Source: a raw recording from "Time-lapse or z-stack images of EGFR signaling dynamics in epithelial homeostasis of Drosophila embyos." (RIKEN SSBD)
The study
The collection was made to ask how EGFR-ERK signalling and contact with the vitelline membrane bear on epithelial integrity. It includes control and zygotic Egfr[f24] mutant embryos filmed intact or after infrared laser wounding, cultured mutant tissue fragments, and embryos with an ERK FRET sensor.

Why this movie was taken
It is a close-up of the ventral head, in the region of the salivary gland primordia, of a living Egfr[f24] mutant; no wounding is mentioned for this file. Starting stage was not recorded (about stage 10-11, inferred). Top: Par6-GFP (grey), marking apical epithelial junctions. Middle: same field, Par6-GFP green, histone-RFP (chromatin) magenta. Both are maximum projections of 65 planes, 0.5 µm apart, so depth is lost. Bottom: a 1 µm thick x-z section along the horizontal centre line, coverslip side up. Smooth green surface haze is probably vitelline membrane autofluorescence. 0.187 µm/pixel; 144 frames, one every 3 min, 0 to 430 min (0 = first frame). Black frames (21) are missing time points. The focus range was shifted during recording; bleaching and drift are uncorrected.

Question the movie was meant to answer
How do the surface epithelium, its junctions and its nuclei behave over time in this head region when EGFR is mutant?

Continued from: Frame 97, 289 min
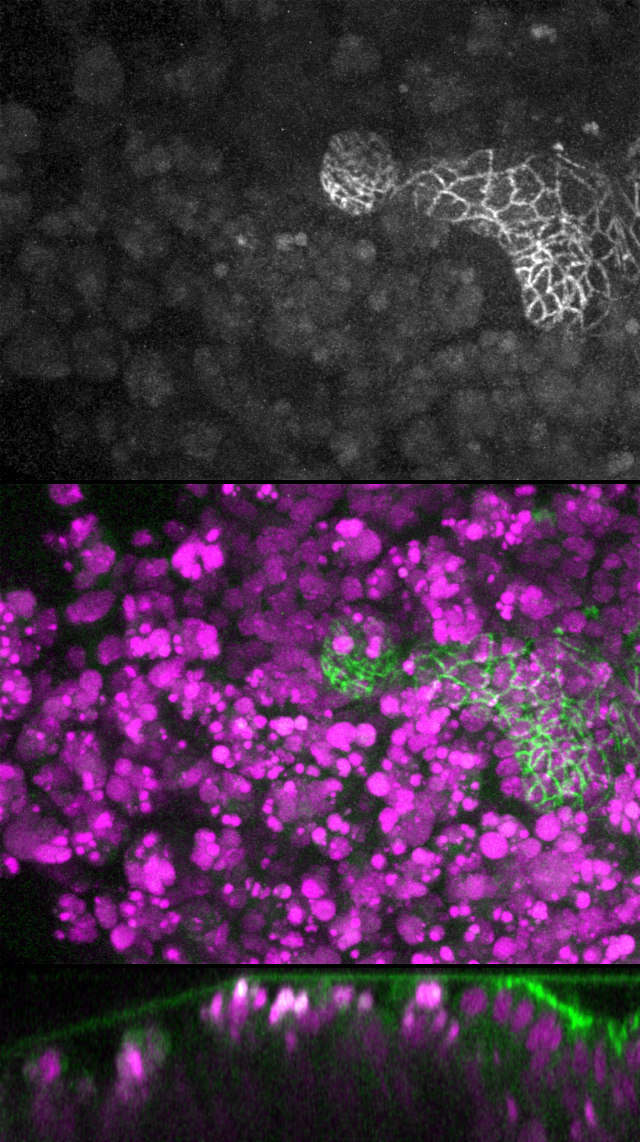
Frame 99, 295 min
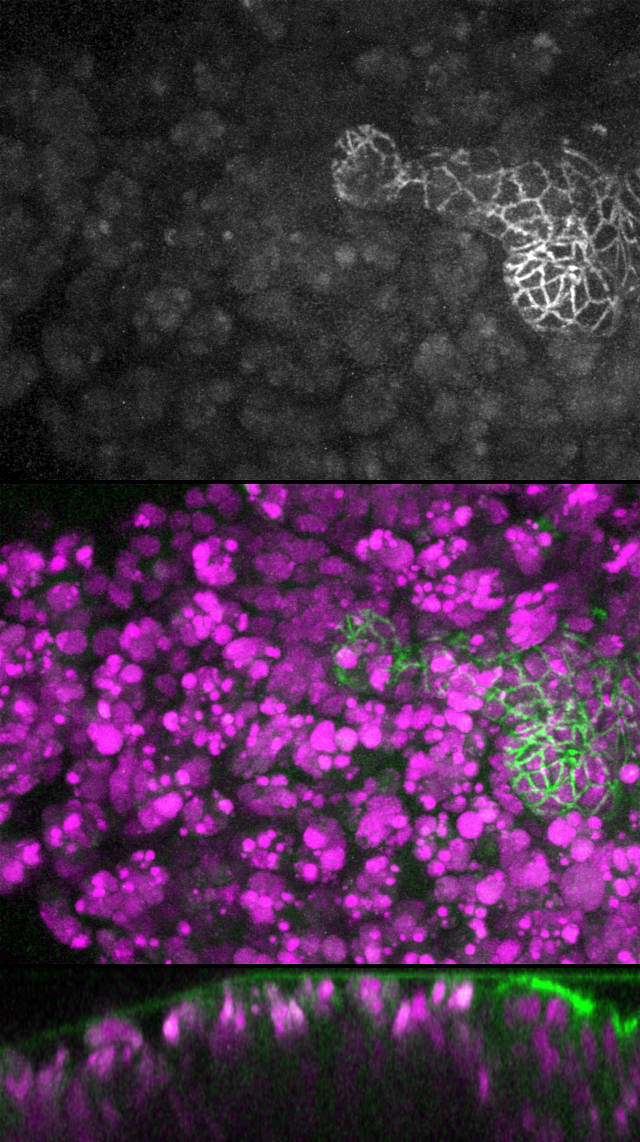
The small lobe stays tethered to the central patch, but its crowded cap is no longer a complete cover. Its width holds near 12 µm while Par6-GFP outlines fade across its middle by 292 min. By 295 min they survive mainly around the rim and in a strand through the neck, so pinching off is still not shown. Histone-RFP bodies overlap the gap, as they already did at 289 min. The cap may be losing junctions or turning to expose a cup, but because these outlines faded and returned earlier, obscuring corpses or brief sinking remain possible.

The patch's far end does the reverse: it broadens from a tapered tongue into a rounded bulge with larger, closed apices and strong junctions. Such rapid opening suggests unfolding, relaxation or pressure from below rather than growth, and further weakens steady constriction there. In the section its junctions still slope from the vitelline membrane into the groove. The corpse clusters reshuffle, with no junction layer over them.

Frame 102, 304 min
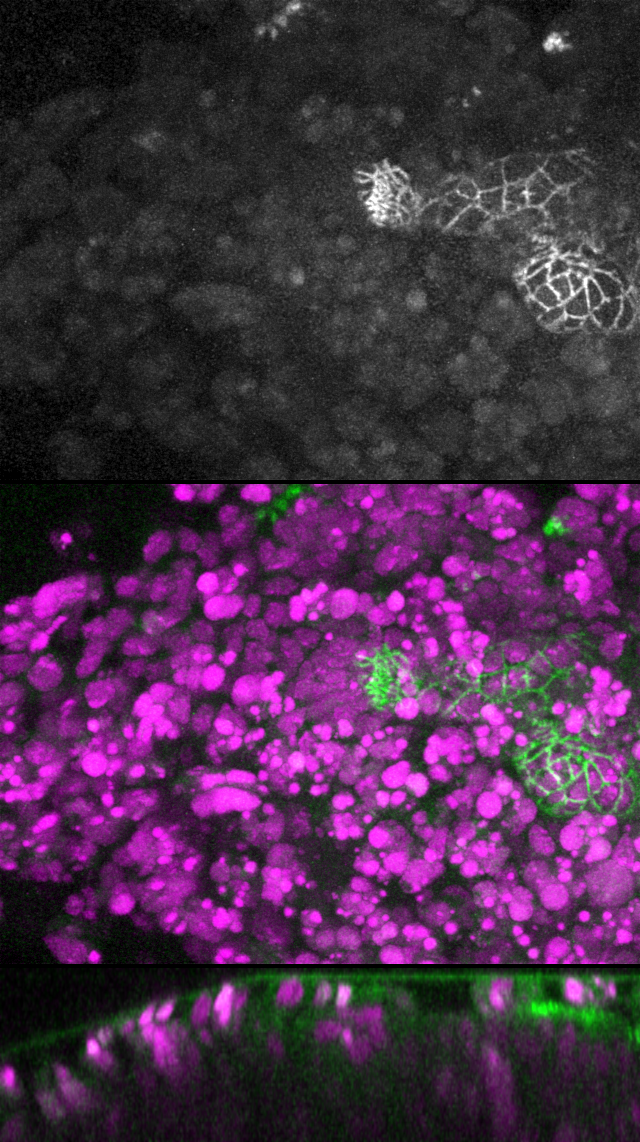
The small lobe draws into a compact, junction-dense knot, so the gap in its cap at 295 min was not lasting junction loss. Its middle is still weakly outlined at 298 min, but by 304 min Par6-GFP marks tightly packed apices about 10 µm across. Contraction or an inward-turned sheet rotating back into view could explain this, and the missing time point hides the transition.

The lobe remains tethered to the central patch. Their connecting cells show broad polygonal apices at 298 min, then fainter, incomplete outlines, consistent with stretching or partial sinking. The patch's far end keeps its dome of wide, closed apices, while the outlines linking it to the bridge thin, suggesting a deepening fold, although tearing is not excluded.

In the section, the patch's junction layer now lies a few micrometres below the vitelline membrane, with histone-RFP bodies between them. Corpses or macrophages therefore occupy the space outside the epithelium here; drift may have brought this lower fold into the section. The neighbouring field remains uncovered.

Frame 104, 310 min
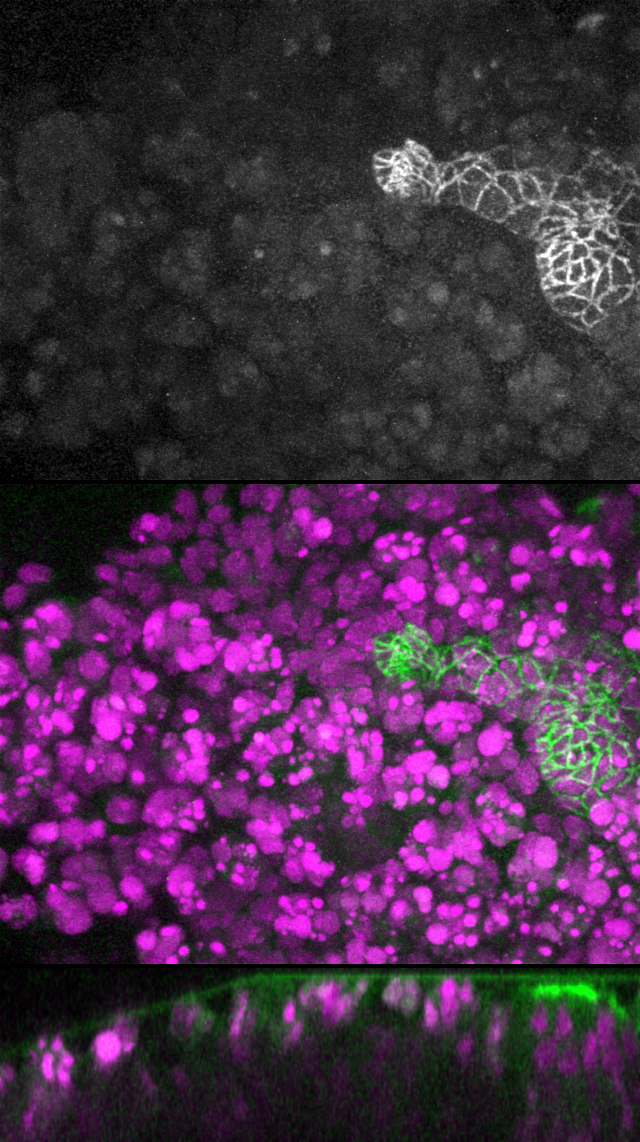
The surviving ventral head epithelium reappears as one continuous strip, which argues against the tear I left open at 304 min between the patch and its bridge. Par6-GFP shows crowded junctions joining the two by 307 min, and by 310 min closed apices run unbroken from lobe to patch. Recovery within minutes fits a fold opening or sunken cells rising better than rebuilt junctions. The bridge's margin facing the corpse field curves smoothly inward, as a sheet pulled between two anchored ends might, yet no strong Par6-rich cable lines it.

In the section, the patch's junction layer rises from about 5 to 2 to 3 µm below the vitelline membrane, with nuclei beneath it and no histone-RFP bodies left above. Corpses or macrophages may have been squeezed aside or moved away, but the tissue also shifted 3 to 5 µm, so the section may simply cut a higher part of the dome. The small lobe stays compact and tethered. Histone-RFP clusters keep rearranging in the field beside it, still without a junction layer.

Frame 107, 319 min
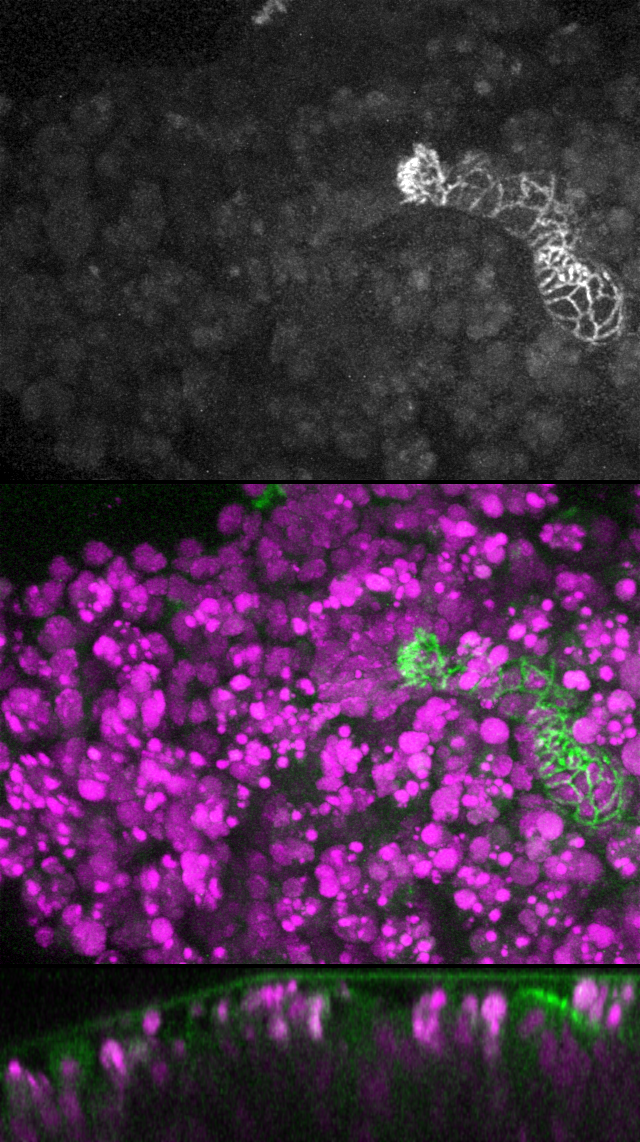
The surviving strip folds at its far end, so the patch's wide dome becomes a narrow-waisted bulb. Par6-GFP shows it narrowing into a tongue by 313 to 316 min. By 319 min small, crowded apices form the waist while cells at the tip keep wide, closed apices. Apical constriction at the waist, or a fold squeezing the sheet there, could produce this pattern, and the intact junctions argue against disintegration.

In the section, the junction layer changes from nearly flat to sloping about 5 µm inward, with histone-RFP bodies above its lower end. Part of the patch has therefore probably dipped beneath corpses or macrophages, although drift also moves the section. This could explain why its flank-side outlines disappear.

The small lobe moves about 4 µm toward the patch. Its outlines dim at 313 min as a diffuse histone-RFP mass overlaps it, then return densely packed, again favouring temporary obstruction over junction loss. The bridge looks fainter but still connected, and the corpse field remains uncovered.

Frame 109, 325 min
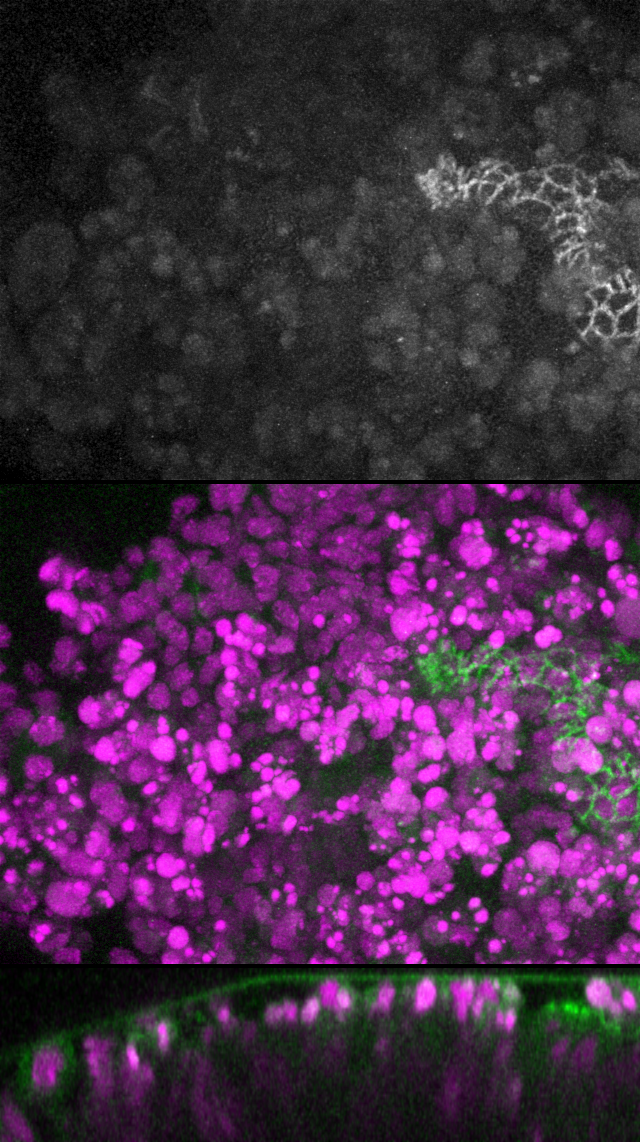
The surviving strip unfolds along its bridge while its waist pulls or sinks deeper. By 325 min Par6-GFP outlines broad, closed cells across most of the bridge, which was faint at 319 min, so tissue hidden in a fold has probably opened out. The small lobe contracts into a tight wedge at 322 min, then dims at 325 min. It has faded and recovered several times, so this need not be junction loss.

At the waist, crowded apices spread into a ladder of narrow cells at 322 min, and a gap then separates them from the wide-celled bulb. A large histone-RFP mass lies at that gap. In the section, the waist's junction layer flattens about 5 µm below the vitelline membrane, supporting a deepening fold more than a tear. The bulb moves about 5 µm, partly out of view, so its full shape is lost.

Some nuclei look stretched only at 322 min, probably from motion during the stack. The corpse field remains uncovered.

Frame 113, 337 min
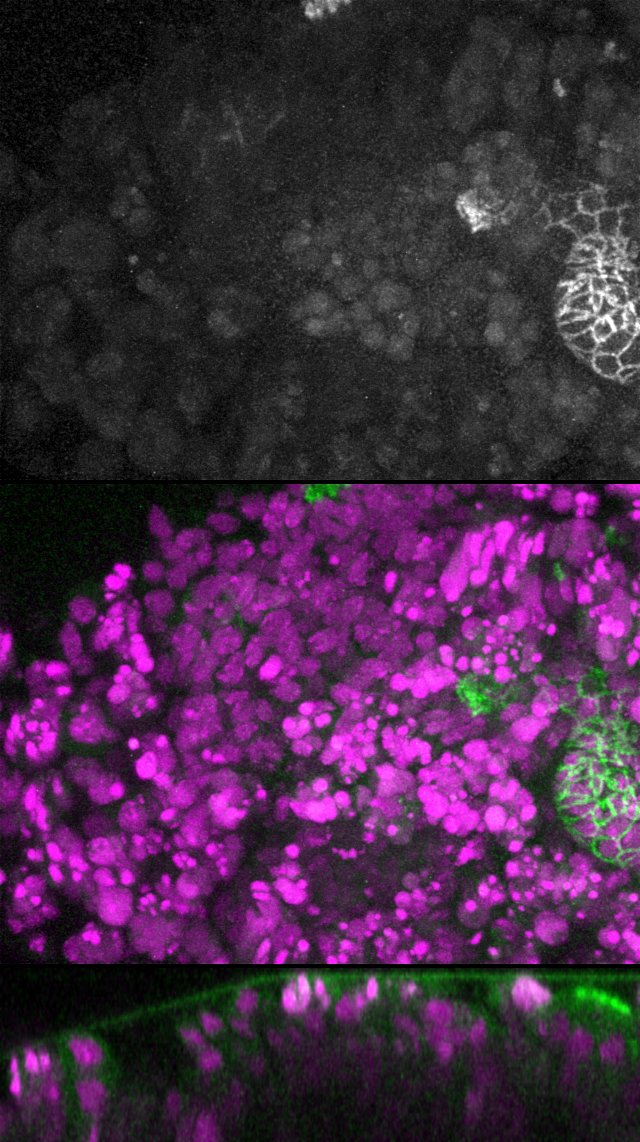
The surviving strip reopens at its waist while its bridge to the small lobe narrows or sinks. By 328 min Par6-GFP outlines join the waist and bulb across the gap seen at 325 min. By 337 min they form one smooth dome, with narrow, parallel cells over its middle and wider apices at the tip. In the section, its junction layer rises to about 3 µm below the vitelline membrane. Such rapid recovery supports a fold opening, perhaps under pressure from below, and weakens the tearing alternative; part of the bulb has also drifted back into view.

The lobe moves about 7 µm toward the patch and compacts into a bright knot roughly 6 µm across. The broad bridge cells next to it fade from 328 min, leaving only faint traces, so contraction may be pulling them into a fold. Junction loss or obscuring corpses are also possible, and detachment is not shown.

Histone-RFP clusters keep rearranging, probably carried by macrophages, without a junction layer covering them.

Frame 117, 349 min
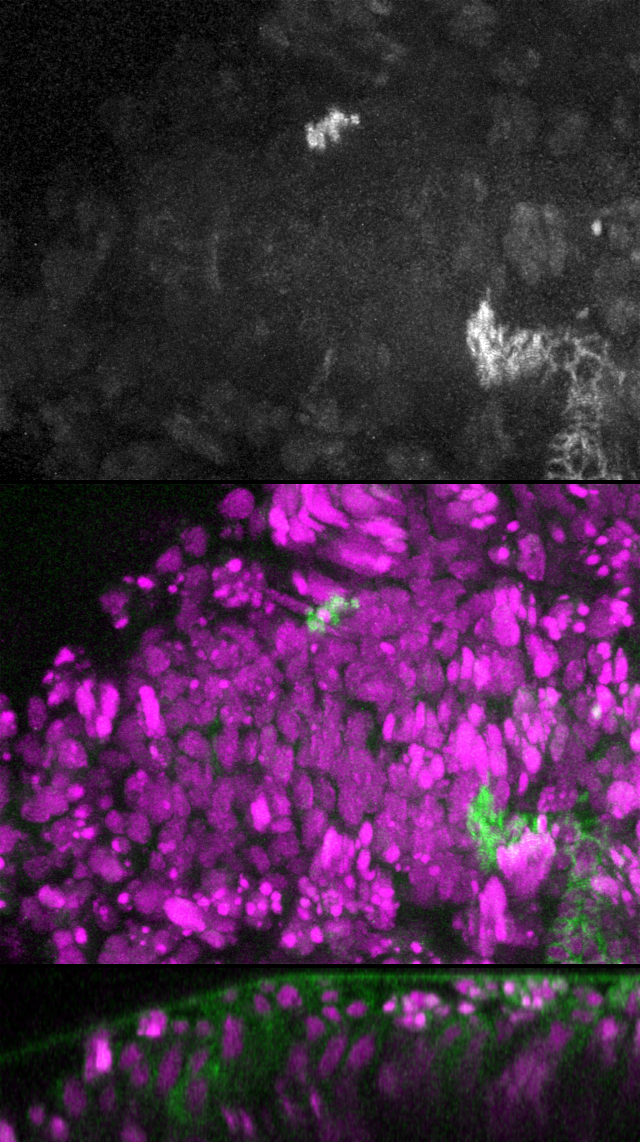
The surviving strip is carried about 20 µm as the ventral head tissue shifts or rolls, still joined to its small lobe. The lobe and a separate Par6-rich island, entering from beyond the field, travel similar distances in the same direction. Bulk movement fits this better than migration; its cause is unknown.

The movement is fast enough to distort cells within a stack. At 346 to 349 min nuclei across the field are drawn out along the direction of travel, yet many stay compact in the section, which cuts across that direction. The lobe, a tight knot at 340 min, is stretched the same way, so its change into a strip about 12 µm long need not be an unfolding. Weakly outlined cells still link it to the patch at 349 min, which argues against detachment. The patch's bulb leaves view, so its dimming is not breakdown.

Much of the globule field gives way to dimmer nuclei. In the section, small histone-RFP bodies lie above larger, deeper nuclei, without a clear junction layer between them. Different tissue now fills the view, so neither corpse clearance nor resealing is shown.

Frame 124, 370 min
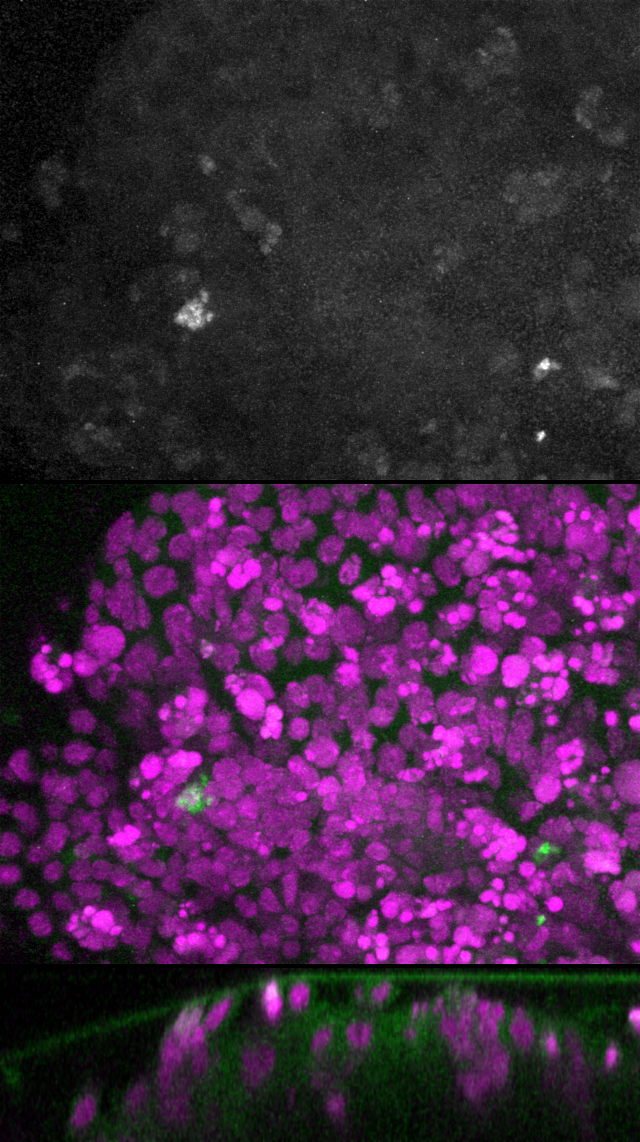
Bulk movement carries the surviving strip out of view and exposes cells with no epithelial cover. At 352 min the lobe is a round Par6-rich knot joined to the patch's broad, closed apices. It is drawn into a narrow spindle at 355 min, when nuclei are streaked the same way, so motion during the stack explains that shape; lobe and patch have both left the field by 364 min. The separate island moves the same way, about 40 µm in 21 min, so the strip's disappearance is not breakdown.

As the island crosses the section at 361 to 364 min, its junctions form a small cap near the vitelline membrane. The nuclei beside it lie close beneath the membrane without a Par6-GFP layer, so the island is an isolated surface remnant here. Those cells are probably internal tissue, perhaps neural or mesodermal, exposed by ectoderm loss.

By 370 min, rounded nuclei sit among dark gaps and histone-RFP globule clusters, probably corpse-laden macrophages. Different tissue is in view, so progressive loosening is not shown, but neither is resealing.

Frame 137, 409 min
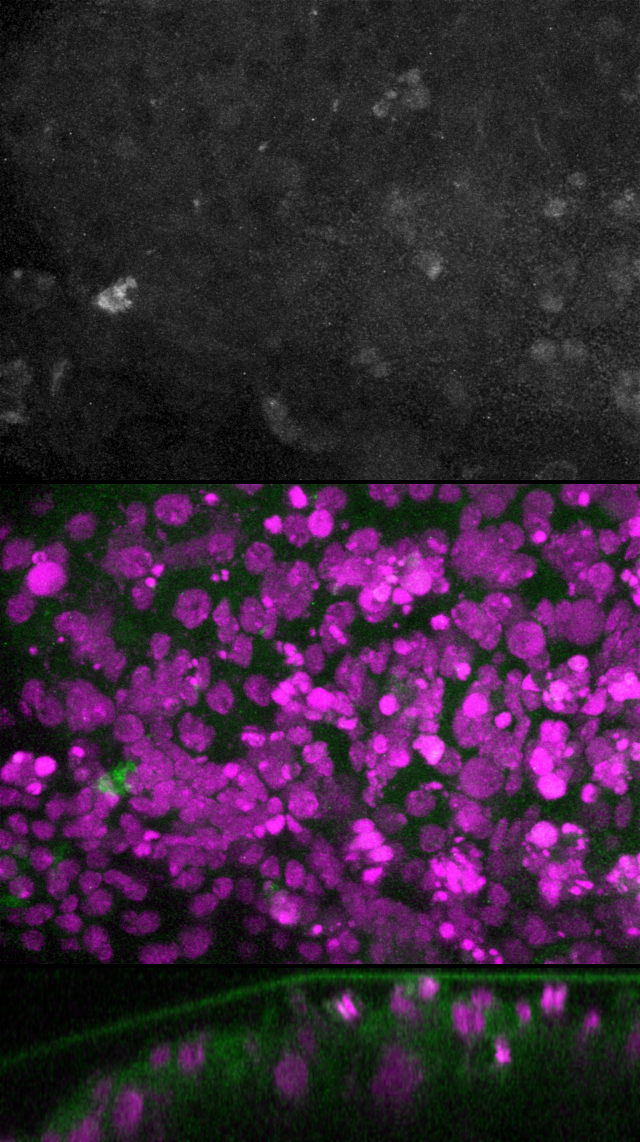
The exposed ventral head remains without an epithelial cover, while corpses are still being gathered and moved among its surviving cells. Histone-RFP globules sit in rounded clusters that rearrange from frame to frame as the oval nuclei around them stay largely intact. This fits mobile macrophages holding several corpses each, though no single cluster can be followed reliably. Faint Par6-GFP patches coincide with many of them, so engulfed epithelial debris is a likely source; autofluorescence or bleed-through could look the same.

One Par6-rich clump persists at the margin of a compact mass of small nuclei, possibly neural tissue. Clump and mass shift together by about 15 µm, mostly after 391 min, so the clump is probably attached and carried passively. It shows no expanding sheet of apices. A smaller Par6-rich fragment drifts out of view.

In the section, nuclei still lie beneath the vitelline membrane without a junction layer. The gaps among nuclei look wider by 409 min, but tissue movement prevents calling this progressive loosening. Streaked nuclei at 391 min are probably motion during the stack.

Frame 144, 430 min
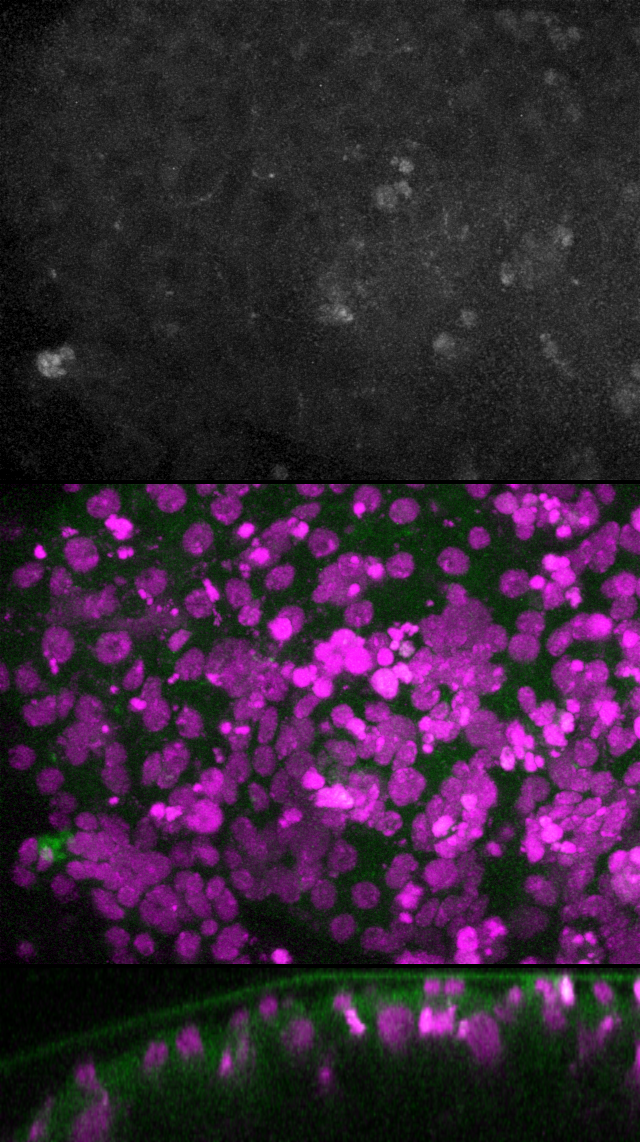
The uncovered ventral head ends the movie without resealing, and its cells keep moving past one another. The compact nuclear mass and its Par6-rich clump travel together by about 17 µm, mostly after 415 min, further support for passive carriage. Between 424 and 427 min the clump barely moves, while a large globule cluster and nearby tissue shift roughly 5 to 10 µm. Local flow or pulling between loosely joined cells could cause this; macrophage crawling may add to it. That cluster gathers bright histone-RFP bodies, some also Par6-positive, so corpse handling probably continues, though engulfment is not resolved.

In the section, spaced nuclei follow the embryo's curved surface without a Par6-GFP belt, and short Par6 threads elsewhere form no closed outlines. Bleaching could hide weak junctions, but no recognizable epithelium remains here. Over the whole movie, the sheet began placode constriction, then opened where rounded cells pushed out apically amid widespread death; surviving pieces folded and drifted away rather than closing the gap. Without a control, that sequence does not prove EGFR loss caused each step.

